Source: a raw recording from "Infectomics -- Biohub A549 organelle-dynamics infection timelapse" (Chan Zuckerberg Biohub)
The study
Live A549 human lung adenocarcinoma cells carrying fluorescent reporters are filmed on a combined label-free and light-sheet microscope, with or without virus. With this marker the archive holds 9 uninfected fields (well A1) and 45 fields given dengue virus at MOI 5 (wells A2, A3, B1, B2, B3).

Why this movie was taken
It is one dengue field (MOI 5, well B3) of that collection, made to follow cell structures over time during infection; it was not chosen for what it shows. Left panel: fluorescence, green = G3BP1 (cytosolic; gathers in stress granules), magenta = pAL40, a viral infection reporter. From general knowledge, not the record, such flavivirus sensors are anchored in the endoplasmic reticulum and move into the nucleus once cut by the viral protease. Right panel: label-free phase of the same field, one plane. 67 frames, 30 min apart, 5 to 38 h after infection (taking the archive's hours post perturbation as the first frame); 0.227 µm per pixel. Frame 42 is empty and shown black. Fluorescence is a projection that may not span the whole cell depth, shown at gamma 0.7 with fixed contrast; bright parts can saturate. Bleaching, drift and focus are uncorrected.

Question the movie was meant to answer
Do the distribution of G3BP1, the infection reporter and the shape of the cells change over this period after dengue virus is added, and if so, when and in which cells?

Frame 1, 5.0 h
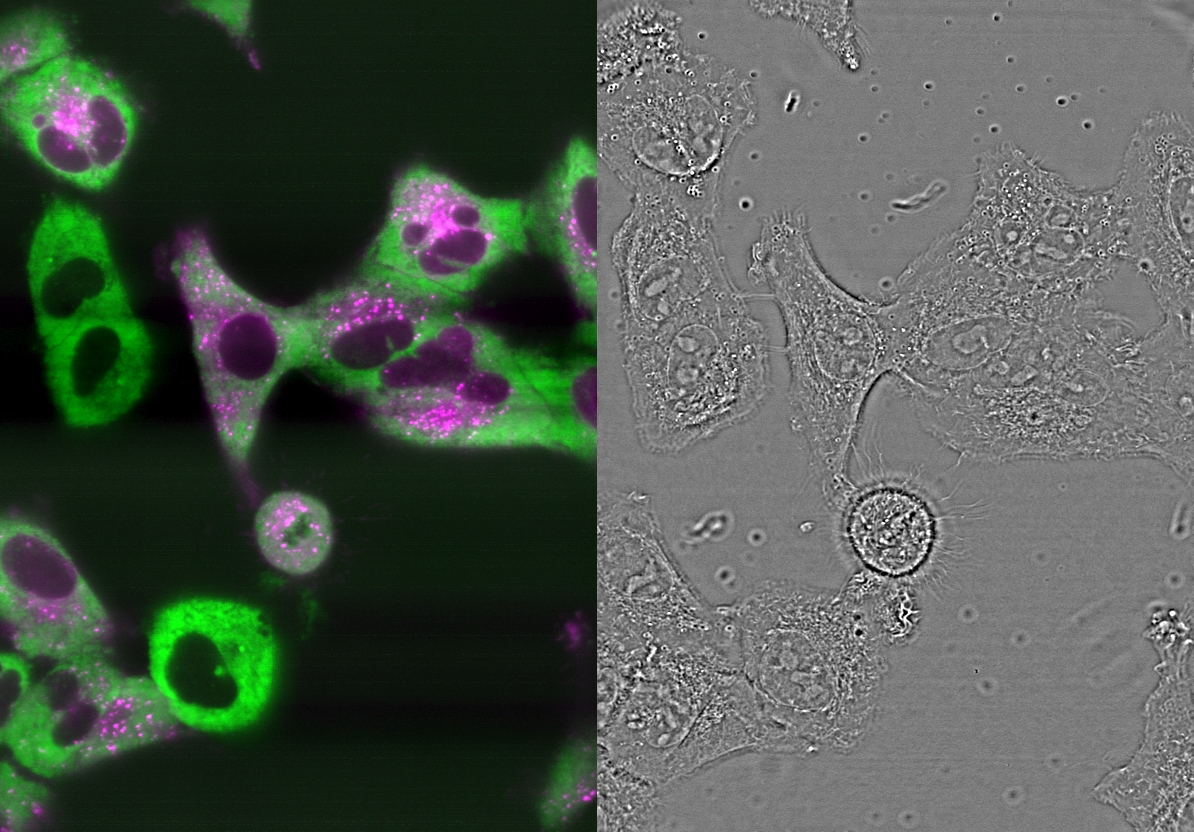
These A549 lung epithelial cells carry two readouts of a dengue infection. G3BP1 is an RNA-binding protein normally dispersed in the cytosol; when stress stalls translation, it condenses with untranslated mRNA into stress granules. In other work, flaviviruses often suppress these granules. The pAL40 sensor should stay on ER membranes, where dengue also replicates, until the viral NS2B-NS3 protease is made and cuts it, freeing the reporter to enter the nucleus. The movie therefore asks whether and when each cell makes active protease, and whether G3BP1 and cell shape change with it.

At 5 h, no cell shows clear evidence of either response. G3BP1 fills the cytoplasm smoothly and is excluded from nuclei, without obvious granules. pAL40 lies in cytoplasmic haze and bright puncta, often clustered beside the nucleus; the puncta may be reporter aggregates or lysosomal accumulations. Nuclei of reporter-positive cells carry only a faint signal, a baseline for later comparison. A pair of neighbours and one G3BP1-bright cell show little or no pAL40, so they may be unable to report infection. Several cells have lobed or multiple nuclei. Most are spread and attached; one has rounded up on retraction fibres, with a central G3BP1-poor region that is probably condensed chromosomes, suggesting mitosis rather than death.

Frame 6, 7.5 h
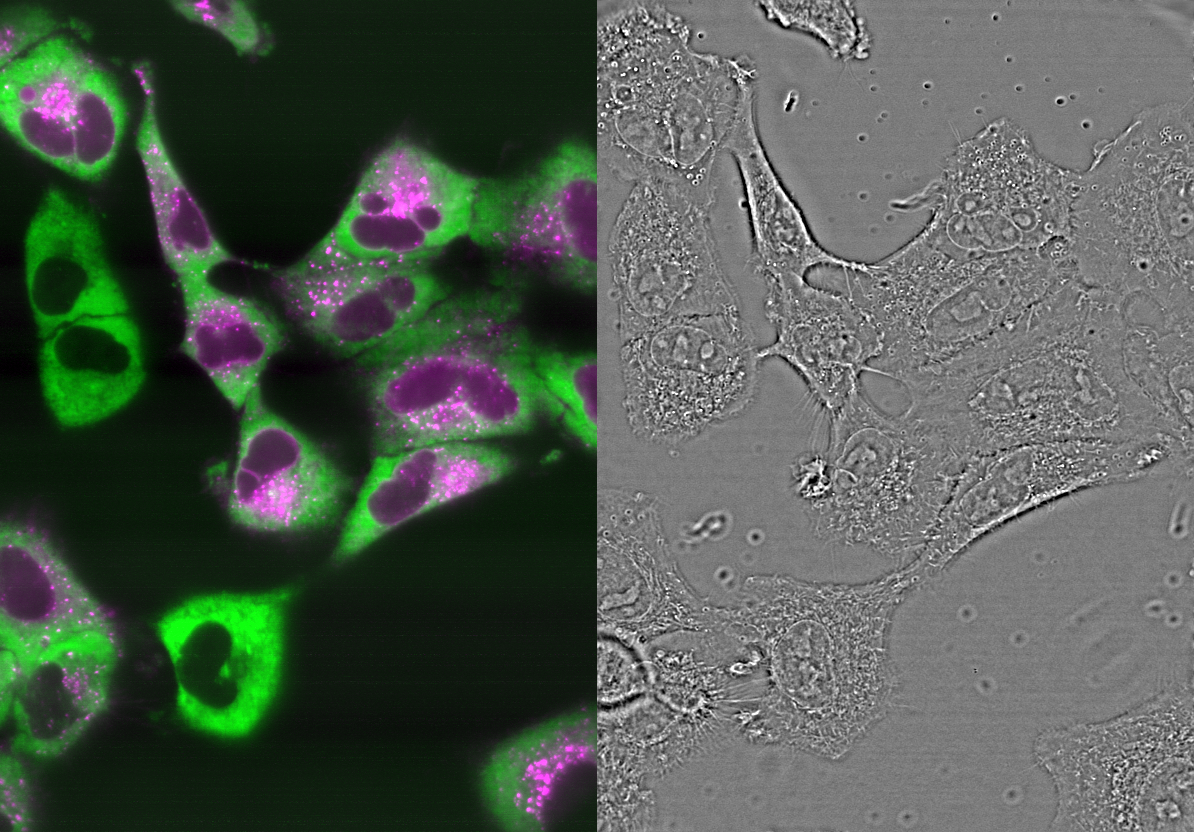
The cells are still cycling normally enough to divide at 5 to 7.5 h, so early infection, if established, has not stopped mitosis here. The rounded cell did divide, as suspected: by 5.5 h it had become two daughters, which then flattened and spread. Its triangular neighbour followed, rounding up with a central G3BP1-poor region at 5.5 h, splitting by 6.0 h, then respreading as two slender, elongating cells.

Each daughter of the first pair rebuilt a nucleus in unequal lobes, probably because some chromosomes were enclosed separately; this could explain the lobed nuclei elsewhere. pAL40 puncta passed to both daughters and gathered beside the re-formed nuclei, which fits organelles regrouping near the centrosome.

G3BP1 stays diffuse, without obvious stress granules. One second-pair daughter and a large lobed nucleus show somewhat more nuclear pAL40, but overlying puncta, and in the daughter mixing while the nuclear envelope was open, could explain this without protease. The pAL40-poor pair remains unchanged.

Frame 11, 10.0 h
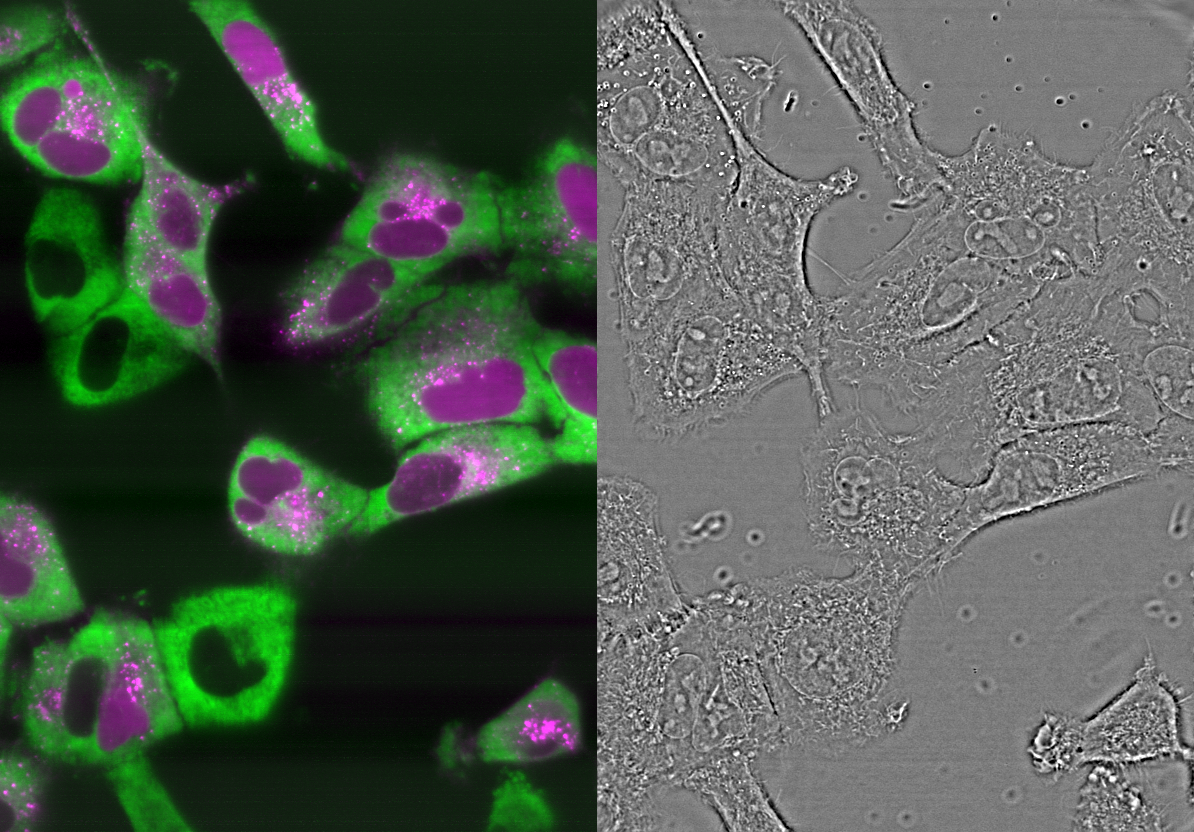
Dengue protease has probably become active in several cells: pAL40 now fills nuclei that were faint at 7.5 h. The increase builds gradually and is clear by 9 to 9.5 h, most strongly in the slender cell entering from above, the large-nucleus cell and its neighbours at the field edge. The smooth nuclear signal there makes overlying puncta an inadequate explanation, and mixing during mitosis cannot explain cells that stayed spread throughout. Nuclei of the pAL40-poor pair and the G3BP1-bright cell stay dark, arguing against a general rise in background. In uninfected fields filmed over the same hours, nuclei stay as dim as or dimmer than the cytoplasm around them, so slow leakage without virus is unlikely. In infected U2OS cells, a similar ER-anchored sensor also began entering nuclei about 8 h after dengue was added, and not in mock cells (PMC9640912).

Bright cytoplasmic puncta persist, so that pool has not emptied; it may be aggregated or lysosomal reporter that the protease cannot reach.

G3BP1 remains diffuse even in cells with bright nuclei, so this early reporter response brings no visible stress granules. Cells also stay spread and motile: the second pair of daughters broadens against the pAL40-poor pair.

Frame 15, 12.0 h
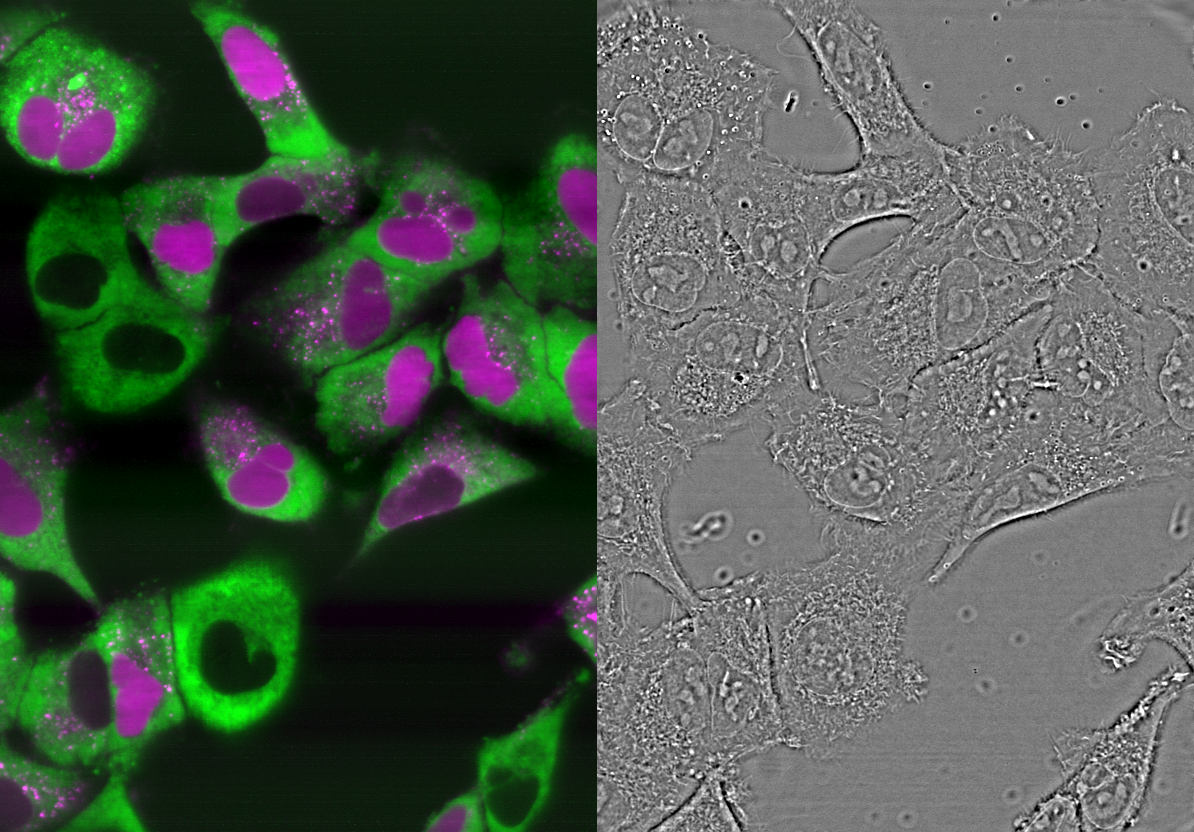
Reporter-positive cells are still dividing, and one division shows that nuclear pAL40 is a soluble pool. The large-nucleus cell was in metaphase at 11.0 h: its aligned chromosomes excluded G3BP1, and pAL40 had dispersed through the cell. By 11.5 h it had two daughters with pAL40 back in their re-forming nuclei, brighter still at 12.0 h, so rapid import probably recaptured the freed reporter. This fits cleavage, though not proof of it, and suggests that protease activity at this level does not block mitosis.

Nuclear pAL40 also rises in the lobed-nucleus cell below and in one second-pair daughter, while its sister stays dimmer: sisters are diverging. The pAL40-poor pair and G3BP1-bright cell remain dark.

In the multinucleate cell at the upper corner, the small nuclear body loses pAL40 between 11.5 and 12.0 h, and a compact G3BP1-rich body appears in its place. Its envelope probably ruptured, spilling the imported reporter and exposing contents that G3BP1 binds; a local condensate is possible. In the same half hour small G3BP1 puncta start to scatter through this cell's cytoplasm, perhaps the first stress granules. Other cells lack them.

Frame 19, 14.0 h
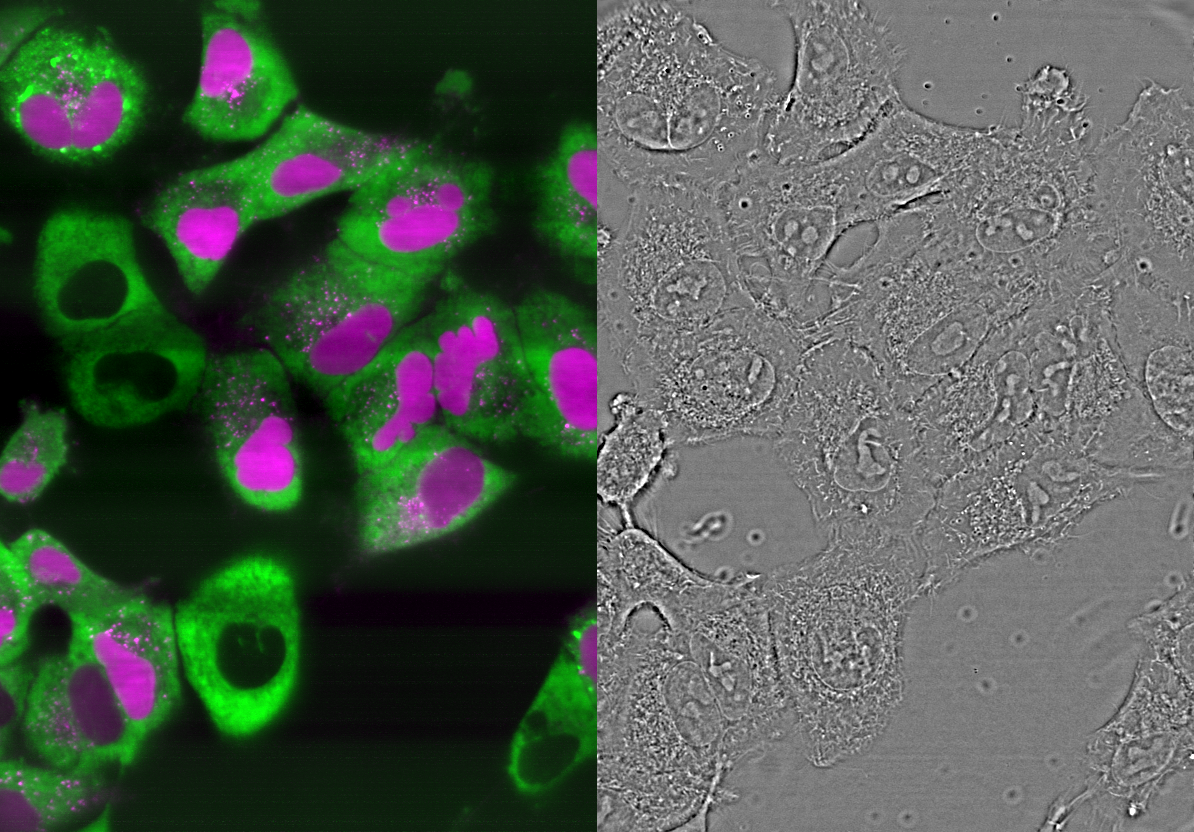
Protease activity probably keeps spreading and building: cells that lagged at 12 h now accumulate nuclear pAL40. The slower second-pair daughter is catching up with its sister, and the triangular cell's nucleus more than doubles its signal while its outline broadens, so narrowing alone cannot explain the rise. The pAL40-poor pair and G3BP1-bright cell remain dark.

A reporter-positive cell at the field edge rounds up with dispersed pAL40 at 13.5 h. By 14.0 h two apparent daughters have pAL40 back in their nuclei, again consistent with a soluble pool being reimported after mitosis. The large-nucleus cell's two daughters have developed increasingly lobed nuclei, probably from missegregation or cytoskeletal forces. Uninfected cells that divide at about this time also rebuild lobed nuclei, so infection is not needed for it.

The multinucleate cell diverges: the G3BP1 puncta that began at 12.0 h multiply into many cytoplasmic bodies by 12.5 to 14.0 h while the cell becomes more compact. These resemble stress granules. The small nucleus ruptured in the same half hour as they began, so rupture may have set off the stress, or both may share a cause. Infection or cell-specific damage could lie behind this, since equally bright-nucleus neighbours keep G3BP1 diffuse.

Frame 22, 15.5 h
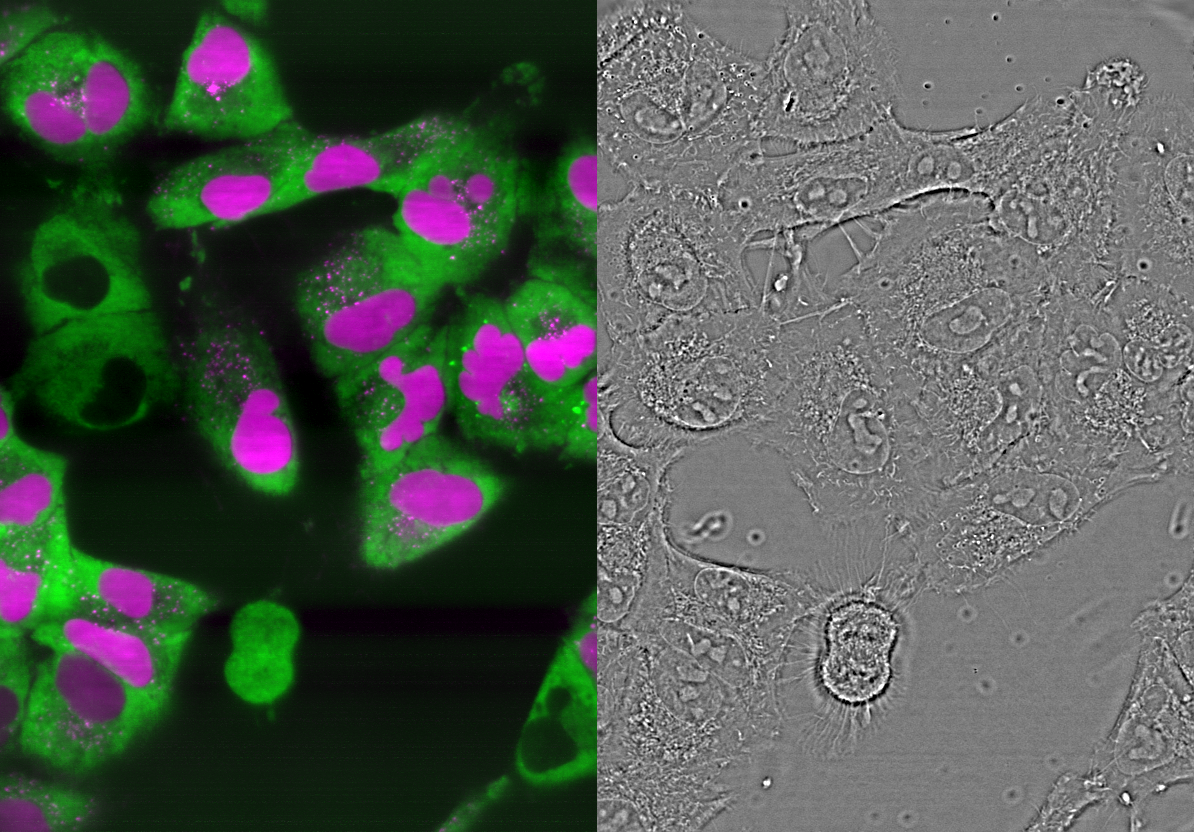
The multinucleate cell has largely reversed its G3BP1 condensation: the cytoplasmic bodies are still numerous at 14.5 h, drop sharply by 15.0 h and are nearly gone by 15.5 h, while its nuclei keep pAL40. Dissolution within about an hour fits stress granules better than irreversible aggregates and suggests transient stress that this cell survived; suppression of granules by the virus is possible but untested. A few small G3BP1 puncta appear in the dividing group at the field edge, too few to call a response.

Division continues with or without reporter signal. The pAL40-dark, G3BP1-bright cell still excludes G3BP1 from its infolded nucleus at 15.0 h, then is in cytokinesis by 15.5 h, pinched at its equator on retraction fibres. At the field edge, a positive cell disperses pAL40 at 14.5 h, rounds up by 15.0 h and apparently yields daughters with refilled, lobed nuclei at 15.5 h.

The triangular cell's nuclear pAL40 rises further, while one nucleus in the lower cluster stays dimmer than its neighbours, so reporter accumulation remains uneven.

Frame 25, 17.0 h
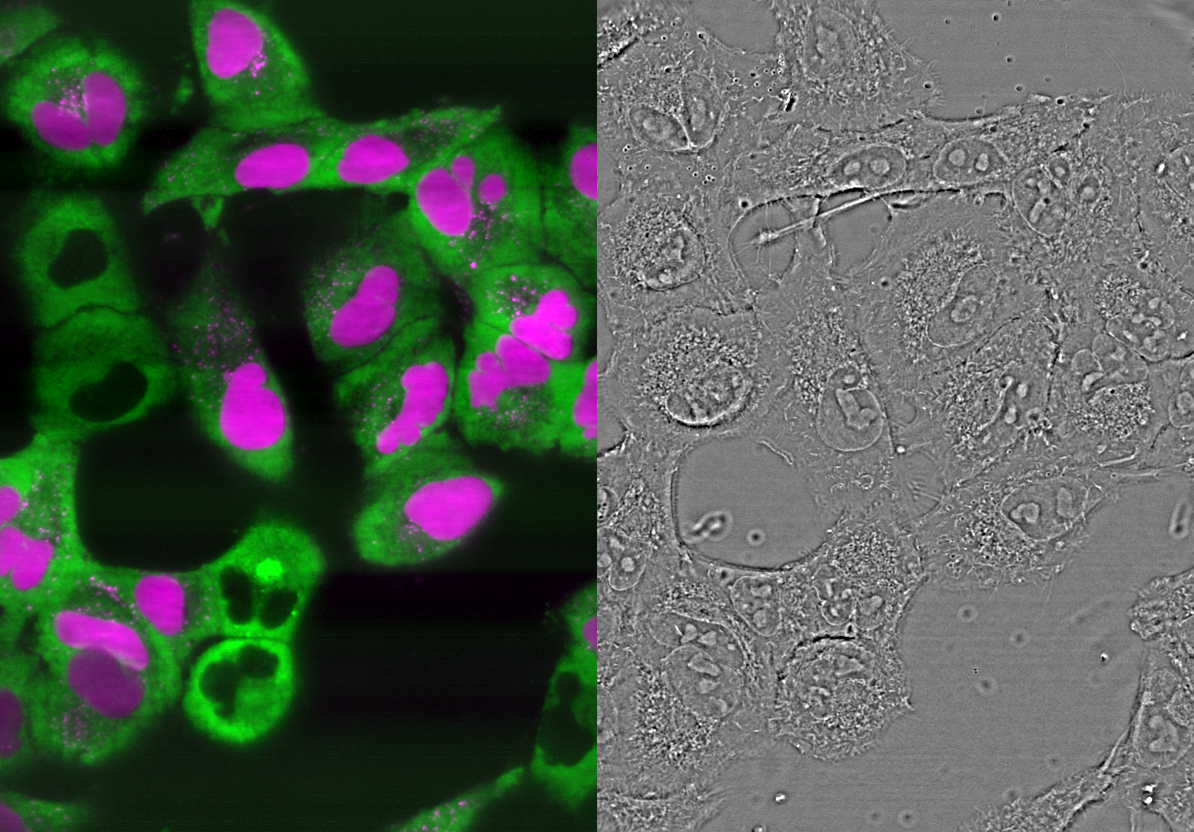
The G3BP1-bright cell completed its division, and its daughters diverge: one forms a G3BP1 condensate while its sister keeps G3BP1 diffuse. By 16.0 h both have separated, re-formed G3BP1-excluding nuclei and begun reattaching, the upper one settling against the lower cluster. Their nuclei then become deeply lobed by 16.5 to 17.0 h. Uninfected daughters do the same, so this nuclear remodelling is probably a trait of the line or of the culture and imaging conditions rather than of infection. Small G3BP1 puncta appear in the upper daughter at 16.0 to 16.5 h, then one large body lies beside its nuclear cleft at 17.0 h. The puncta may have fused or been gathered near the centrosome; a stress granule or another post-mitotic condensate is possible.

Both new nuclei stay pAL40-dark, as do those of the pAL40-poor pair. They probably lack usable reporter, so infection cannot be excluded.

The few G3BP1 puncta in the field-edge dividing group fade by 17.0 h, again suggesting reversible assembly. Nuclear pAL40 persists in the other cells, with the lower cluster's dim nucleus still lagging.

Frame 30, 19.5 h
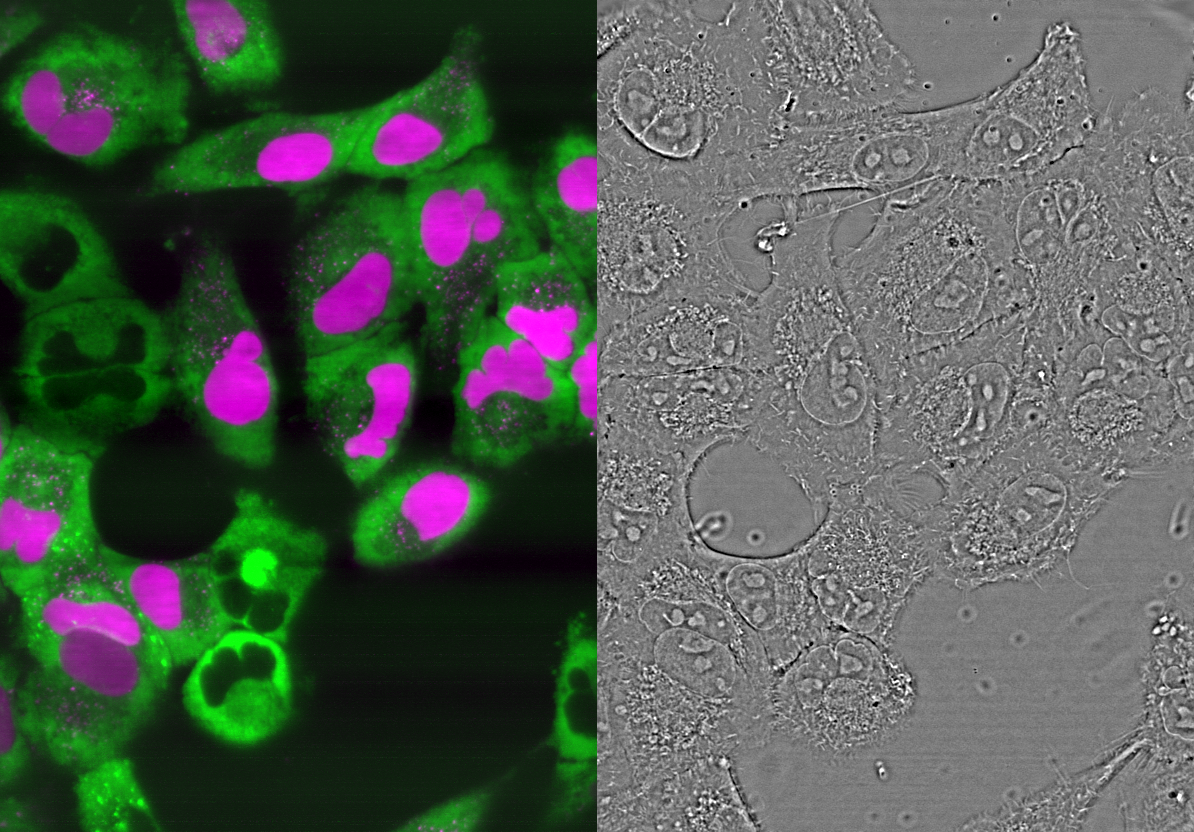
Division still proceeds quickly in cells without visible reporter. The lower cell of the pAL40-poor pair is interphase at 17.5 h, rounded on retraction fibres in anaphase at 18.0 h, with two G3BP1-poor chromosome bands, and two flattening daughters by 18.5 h. Their facing nuclei then become lobed and stay pAL40-dark; whether these cells are infected remains unknown.

The upper G3BP1-bright daughter keeps its condensate beside the nucleus for 2.5 h, and it enlarges. This persistence, unlike the multinucleate cell's quick reversal, favours a stable post-mitotic body or aggregate over a transient stress granule, though prolonged stress remains possible. Its sister stays rounder and keeps G3BP1 diffuse around a horseshoe-shaped nucleus.

A cell at the lower edge blebs at 17.5 to 18.0 h, then spreads into view with G3BP1 puncta. This respreading argues against completed death and could follow division or stress. Nuclear pAL40 persists in the positive cells, mostly with diffuse G3BP1, and the lower cluster's dim nucleus still lags.

